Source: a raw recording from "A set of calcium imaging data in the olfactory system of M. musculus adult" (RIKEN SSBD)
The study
The authors use two-photon GCaMP imaging in living mice at several stages of the olfactory system (sensory neurons, their axon terminals in glomeruli, and mitral/tufted cells) to compare activity during nasal airflow and during odors.

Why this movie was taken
It is one of a series of short scans of the dorsal olfactory bulb in an anesthetized mouse, recording ongoing activity with no odor listed. GCaMP3 reports calcium in mitral/tufted cell dendrites in glomeruli. Both panels show the same 509 x 56 µm strip. Top: fluorescence in gray, lightly smoothed. Bottom: change relative to the mean of the whole movie, blurred by 5 µm; black is no change, red to yellow to white is increasingly above the mean, blue to cyan below it. There are 120 frames, 0.061 s apart, covering 0.0 to 7.3 s. Sniff times and the airflow condition are unknown. There is no motion or bleaching correction, so drift, movement or fading can also produce color. Because the baseline is the whole-movie mean, blue does not by itself mean inhibition. Detector offset was not subtracted, so percentages are approximate. The recording was not chosen for its content and may be uneventful.

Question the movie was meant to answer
Without a listed odor, does calcium in mitral/tufted cell dendrites change over time, and if so where in the strip and with what timing?

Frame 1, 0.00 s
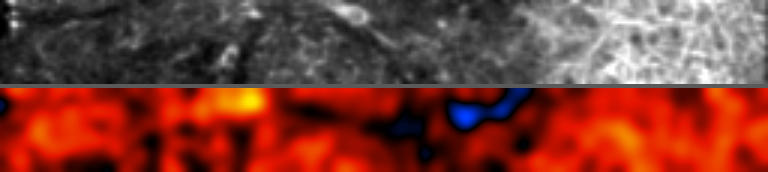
Mitral and tufted cells are the olfactory bulb's output neurons. Each typically sends an apical dendrite into one glomerulus, where its tuft receives glutamate from sensory axons that share a receptor type, while periglomerular and short-axon cells adjust that input. Other work shows that airflow alone can drive this circuit, because some sensory neurons respond to mechanical stimulation as well as odor, so sniffing can produce rhythmic activity without an applied odor. GCaMP3 brightens when calcium enters the dendrites through synaptic receptors and voltage-gated channels, but it smooths spikes over hundreds of milliseconds. The recording asks whether such ongoing activity appears here, and where.

A dense mesh of bright, branching processes fills one end of the strip, probably the dendritic tuft of a strongly labelled glomerulus; its small dark gaps are probably unlabelled cells or axons. The dimmer remainder holds sparser neuropil, a few bright, soma-like profiles that may be tufted cells, and dark bands that may be vessels.

Fluorescence starts above the movie mean almost everywhere, in the mesh and the dim neuropil alike, except for a small patch beside the mesh. The dendrites may be in a shared high-calcium phase, but later bleaching or drift would give the same broad elevation, so one frame cannot establish activity.

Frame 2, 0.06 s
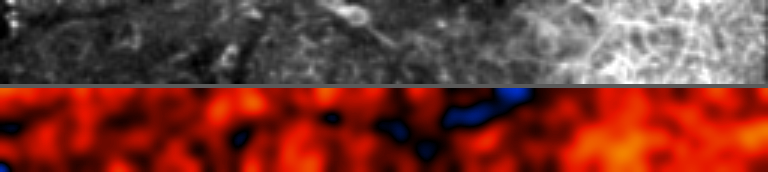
The glomerular dendrites keep their raised signal, and no distinct calcium event has started. The bright mesh stays about 16% above its movie mean, neither gaining nor losing, so the tuft is holding whatever calcium it began with. The finely textured neuropil below the bright soma changes little too.

Only the sparse neuropil at the far end drops clearly, by roughly a tenth of its brightness averaged over about 70 µm. Over so large an area this exceeds photon noise, though noise must add to its patchiness. Calcium clearance seen through GCaMP3 would normally take longer than one 61 ms step, and this is the first step of the scan, so a settling effect is as likely as a neural one. Bleaching or slow drift could still explain the general elevation.

The below-mean patch beside the mesh also persists in nearly the same place, so it is probably not single-frame noise. It could be dendrites that become more active later, or tissue displacement along this edge; it need not be inhibition.

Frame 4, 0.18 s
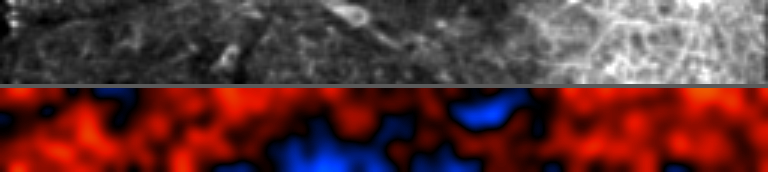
One small territory of dendrites loses signal while its neighbours do not. The finely textured neuropil below the bright soma with its thin process, probably a tufted cell, falls from about 10% above its movie mean to 8% below it between 0.12 and 0.18 s. The low area is dome-shaped and nearly 100 µm wide at the strip's edge, the size of a glomerulus, and it stops short of the soma. It is therefore probably the dendritic tufts of a second, more weakly labelled glomerulus, whose cells share one sensory input and so can lose calcium together as that input pauses.

The fall is quick for GCaMP3, so a small focus shift remains possible. But a sideways shift should brighten some branches and dim others, and here the patch dims almost as a whole while the structures around it hold their positions.

The large tuft stays above its mean but weakens slightly and loses its central peak by 0.12 s, so that peak was probably flicker. The low patch beside the tuft persists and deepens slightly, which still fits later activity there.

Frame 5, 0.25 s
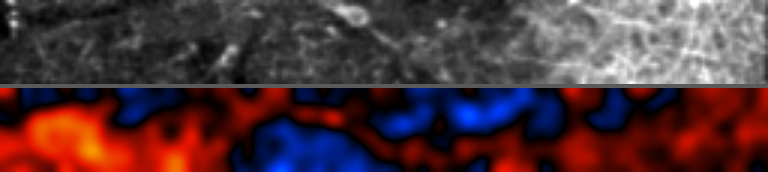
The sparse neuropil at the end farthest from the bright tuft is probably gaining calcium. Its signal climbs from about 21% to 34% above its movie mean in one step, and a patch roughly 50 µm long, already among the higher spots at 0.18 s, becomes the strongest in the strip. The raised area ends against the dark band near the middle of the strip, as expected if one glomerulus there has received its own synaptic input. GCaMP3 can rise this quickly when dendrites depolarize, although one frame cannot establish a transient.

The large tuft moves the opposite way, dropping from about 10% to 4% above its mean and slightly below it in places along one edge, while the glomerulus below the soma remains low. Different glomeruli receive axons carrying different receptors, so opposite changes in neighbouring territories are plausible. A tilt of the tissue could mimic this, but the soma and the branches show no matching displacement.

The smaller low area beside the glomerulus largely recovers. The low patch beside the tuft spreads toward the soma, still without evidence of inhibition.

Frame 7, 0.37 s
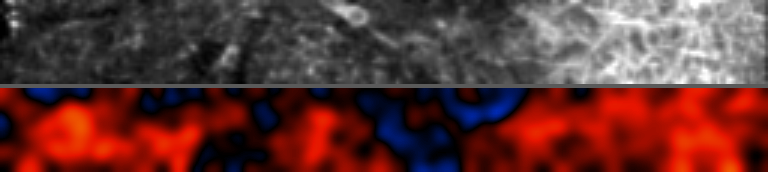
The two glomeruli now regain signal together. The large tuft climbs from about 4% to 12% above its movie mean between 0.25 and 0.37 s, and the glomerulus below the soma rises from 8% below its mean to 12% above it. A fresh volley from sensory axons could load both sets of dendrites with calcium this quickly, since GCaMP3 rises faster than it decays. The preceding dip would then be the pause between two volleys.

The soma lying against the glomerulus does not rise in step, and the tuft's branches do not sharpen beyond noise as the signal returns. That makes a focus shift a weaker explanation, though one swing cannot exclude it. Nor can one swing establish a rhythm.

The far-end neuropil stays elevated but begins to fall from its peak. It has held its raised signal for several frames, which argues against noise and fits GCaMP3 decaying slowly after a local input. The remaining low signal lies between the soma and the tuft.

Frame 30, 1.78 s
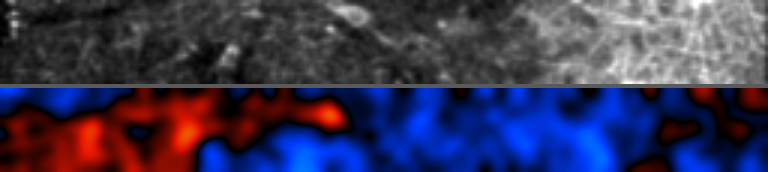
A single cell beside the tuft fires a burst, the clearest calcium event so far. Its barely visible body and a curved process about 60 µm long, reaching the tuft's border, brighten together from about 0.43 s, peak near 0.86 s and fade by about 1.7 s. The process gains roughly three-quarters of its resting brightness. The neighbouring soma keeps its place, and the rise does not follow the tuft, so calcium entry during spiking is likelier than movement. It may be an external tufted cell, a type known to burst spontaneously (PMC8664379).

Meanwhile the two glomeruli settle into a rhythm. The one below the soma peaks at 0.43, 0.80, 1.17 and 1.53 s, and the tuft swings with it more weakly while its average declines, perhaps through bleaching. The spacing, 0.37 s, fits breathing in anesthetized rodents (2 to 4 Hz; PMC7378796). The swings stop sharply at the glomerulus's edge and barely touch the adjacent soma, so they are probably airflow-driven calcium.

The far-end neuropil rises again from about 1.5 s, while the other glomeruli are in a trough by 1.78 s. A thin neurite beside the soma lights up at the same time, probably with calcium of its own.

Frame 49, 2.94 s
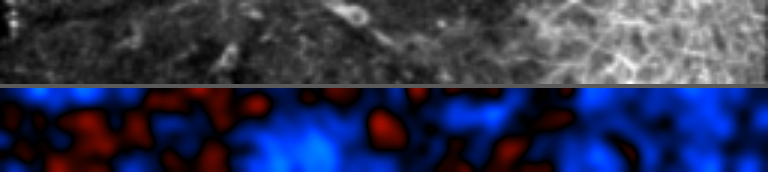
The glomerulus below the soma and the large tuft keep their shared rhythm, with no lasting change. The glomerulus peaks at 1.90, 2.33 and 2.70 s, about 15% above its mean, and falls to about 17% below it by 2.94 s. The tuft follows with swings about a third as large. So regular a cycle, near 0.37 s, is probably set by breathing, each inhalation driving a volley of sensory input that the dendrites then clear.

GCaMP3 blunts but does not abolish such signals; earlier work detected breathing-coupled GCaMP3 fluorescence from mitral and tufted dendrites even before odor (PMC4429559). A fall in about 0.2 s is quick for this indicator, so some focus shift could add to it. But the soma touching this glomerulus hardly changes, and its outline does not sharpen or blur in step.

The soma's process behaves differently: it brightens by about 10% from 2.4 s and stays raised as the glomerulus drops, which suggests slow dendritic calcium or gradual drift. The thin neurite beside the soma fades over about half a second after 1.78 s, a decay suited to GCaMP3. The far-end signal also subsides apart from a weaker rise near 2.45 s. The cell beside the tuft stays quiet.

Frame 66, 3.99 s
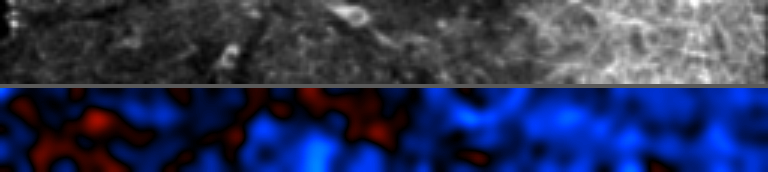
The two glomeruli keep cycling at full strength, but around a lower average. The one below the soma peaks at 3.13, 3.44 and 3.80 s and still swings by roughly 20% of its mean. Its peaks now reach only 6 to 8% above the mean, and its troughs sink to nearly 20% below it by 3.99 s. The tuft does the same on a smaller scale. An unchanged swing on a sinking baseline suggests the breath-driven volleys continue while slower calcium, focus or bleaching shifts underneath.

The low phase at 3.99 s resembles 2.94 s, as expected when the same glomerular territories are driven on each breath. A repeated displacement would also repeat, but the soma's dark centre, probably its GCaMP-poor nucleus, does not sharpen or blur with the cycle.

The soma's process loses its raised signal by about 3.5 s, having held it for about a second. The thin neurite beside the soma brightens again near 3.3 s and fades, probably another small local calcium event. The spot between soma and tuft remains low, so the cell that burst earlier is still quiet.

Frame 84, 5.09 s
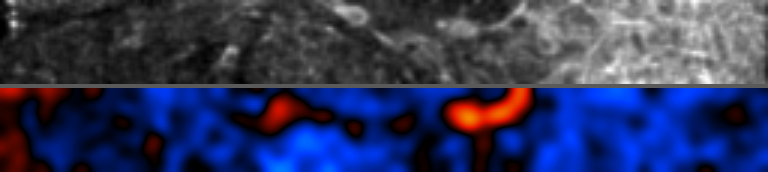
The cell beside the glomerular tuft bursts a second time, more strongly than before. Its body and curved process start to brighten at about 4.1 s, pass half their rise near 4.4 s and stay near their peak from 4.8 s through 5.09 s. The process roughly doubles its resting brightness along about 60 µm, reaching the tuft's border. Body and process rise together, as when spikes spread into the dendrite and open calcium channels throughout. The neighbouring soma stays in place and does not brighten, which favors calcium over drift.

The interval since the first burst is about 4 s, far slower than the 0.37 s cycle, and the cell shows no modulation at that rhythm. It may therefore fire intrinsically, as external tufted cells can, or receive input from another glomerulus. The tuft keeps its small swings around a low average, so it is not visibly recruited.

The far-end glomerulus gives its own slow rise, peaking near 4.2 to 4.4 s, and a strip of dendrites bordering it brightens sharply at 4.97 s, apparently as part of its own rapid cycle. A sharp edge separates these two areas, as between neighbouring glomeruli.

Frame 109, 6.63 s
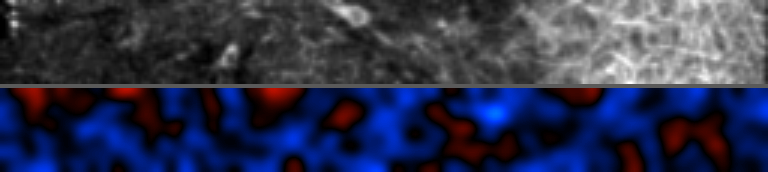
The cell beside the glomerular tuft falls quiet again. Its curved process loses half its rise by about 5.5 s and is close to rest by 6.2 s. Its body lags, reaching half at about 5.9 s and fading later, as expected where a larger volume of cytoplasm clears calcium more slowly. Pumps remove the calcium and GCaMP3 releases it over a second or so. The neighbouring ring-like soma keeps its place and outline throughout, so the return to the earlier dim state confirms a transient rather than steady drift.

The glomerulus below the soma continues its cycle, peaking at 5.28, 5.64, 6.07 and 6.44 s with its average recovering, and the tuft follows weakly. The last fall, from 16% above the mean at 6.44 s to 8% below it at 6.63 s, takes about 0.2 s. That is quick for GCaMP3, but the fall remains confined to the glomerulus while the adjacent soma changes little, so breath-driven calcium is still the better explanation. The partial recovery of both averages means bleaching alone cannot explain the weaker middle peaks.

At the far end, the bordering strip of dendrites flares at 5.8 and again at 6.4 s, while the larger glomerulus beside it stays low.

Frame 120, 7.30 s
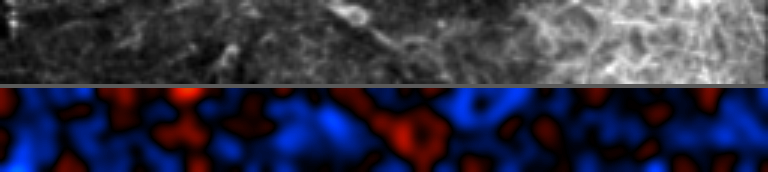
The glomeruli go through their last breathing-like cycles and end without a lasting calcium change. The one below the soma peaks at 6.75 s, dips at 6.99 s and peaks again at 7.12 s. The tuft crests at 7.18 s and returns near its mean by 7.30 s. Each rise fits a volley of airflow-driven sensory input, and the swings again stop at the glomerulus's border, leaving the adjacent soma without a matching rhythm.

The far-end glomerulus adds another slow rise near 6.9 s, out of step with the others, which suggests input of its own. The soma's process brightens slightly from about 7.1 s and stays raised as the tuft sinks; this could be a small dendritic calcium rise or a local focus change.

The cell beside the tuft stays dim and does not burst again. Overall, its two slow bursts are the least ambiguous calcium events here, and the rhythm confined to glomeruli is the most persistent. Without sniff times, its link to breathing is inferred from its rate, and a small contribution from movement in depth cannot be excluded.

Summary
Mitral and tufted cells receive sensory input in glomerular dendritic tufts and carry the bulb's output. Depolarization opens calcium channels, and GCaMP3 reports the calcium as a slow brightening. The strip holds several glomeruli, and each kept its own pattern. A weakly labelled one below the ring-like soma swung by about 14% either side of its mean every 0.37 s, in all 20 cycles. The large tuft followed with about 5%, and a strip at the far-end edge with about 13%. The swings ended sharply at glomerular borders and were only 1 to 2% in the adjacent soma. Sideways tissue shifts were far too small to produce them, so they are probably calcium driven by breathing airflow. Other work supports this: breathing runs at 2 to 4 Hz in anesthetized rodents (PMC7378796), and GCaMP3 in these dendrites can follow it, though weakly (PMC4429559).

One cell beside the tuft behaved differently. Its body and curved process burst twice, at about 0.43 to 1.7 s and, more strongly, 4.1 to 6.2 s, without visibly recruiting the tuft. The far-end glomerulus showed separate slow rises near 0.25, 1.8, 4.3 and 6.9 s.

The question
Yes. Calcium changed without a listed odor, in three ways: a rhythm of about 2.7 Hz confined to glomeruli, two bursts about 4 s apart in one cell along about 60 µm between the ring-like soma and the tuft, and irregular slow rises at the far end. The bursts are the most certain. The rhythm's glomerular shape, uniform direction and absence from the neighbouring soma favor calcium. In another scan of the series, two neighbouring territories swing nearly half a cycle apart, which one shared movement would not readily produce. Sniff times are unknown, so the link to airflow rests on rate alone, and some contribution from movement in depth remains possible.

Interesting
1. One cell burst twice without visible recruitment of the neighbouring tuft or any trace of the breathing-like rhythm. It may burst intrinsically, or belong to a different glomerulus. I am confident of both transients, but not of the cell type or cause. Longer volumetric imaging and a targeted recording with glutamate receptors blocked would test this.

2. Glomeruli a few tens of microns apart differed in how strongly they followed the rhythm, and the far-end one mostly ignored it. Their receptors may differ in sensitivity to airflow. I am fairly confident of the difference, less of the cause. Sniff recording with the nostril closed, alongside a calcium-insensitive label, would test it.

3. The tuft and the glomerulus below the soma sank to a low average near 4 to 5 s, then recovered, while their swings kept their size. Bleaching alone cannot explain the recovery; slow drift or a changing network state could. Motion-corrected recordings lasting minutes, with breathing and anesthetic depth monitored, would test it.

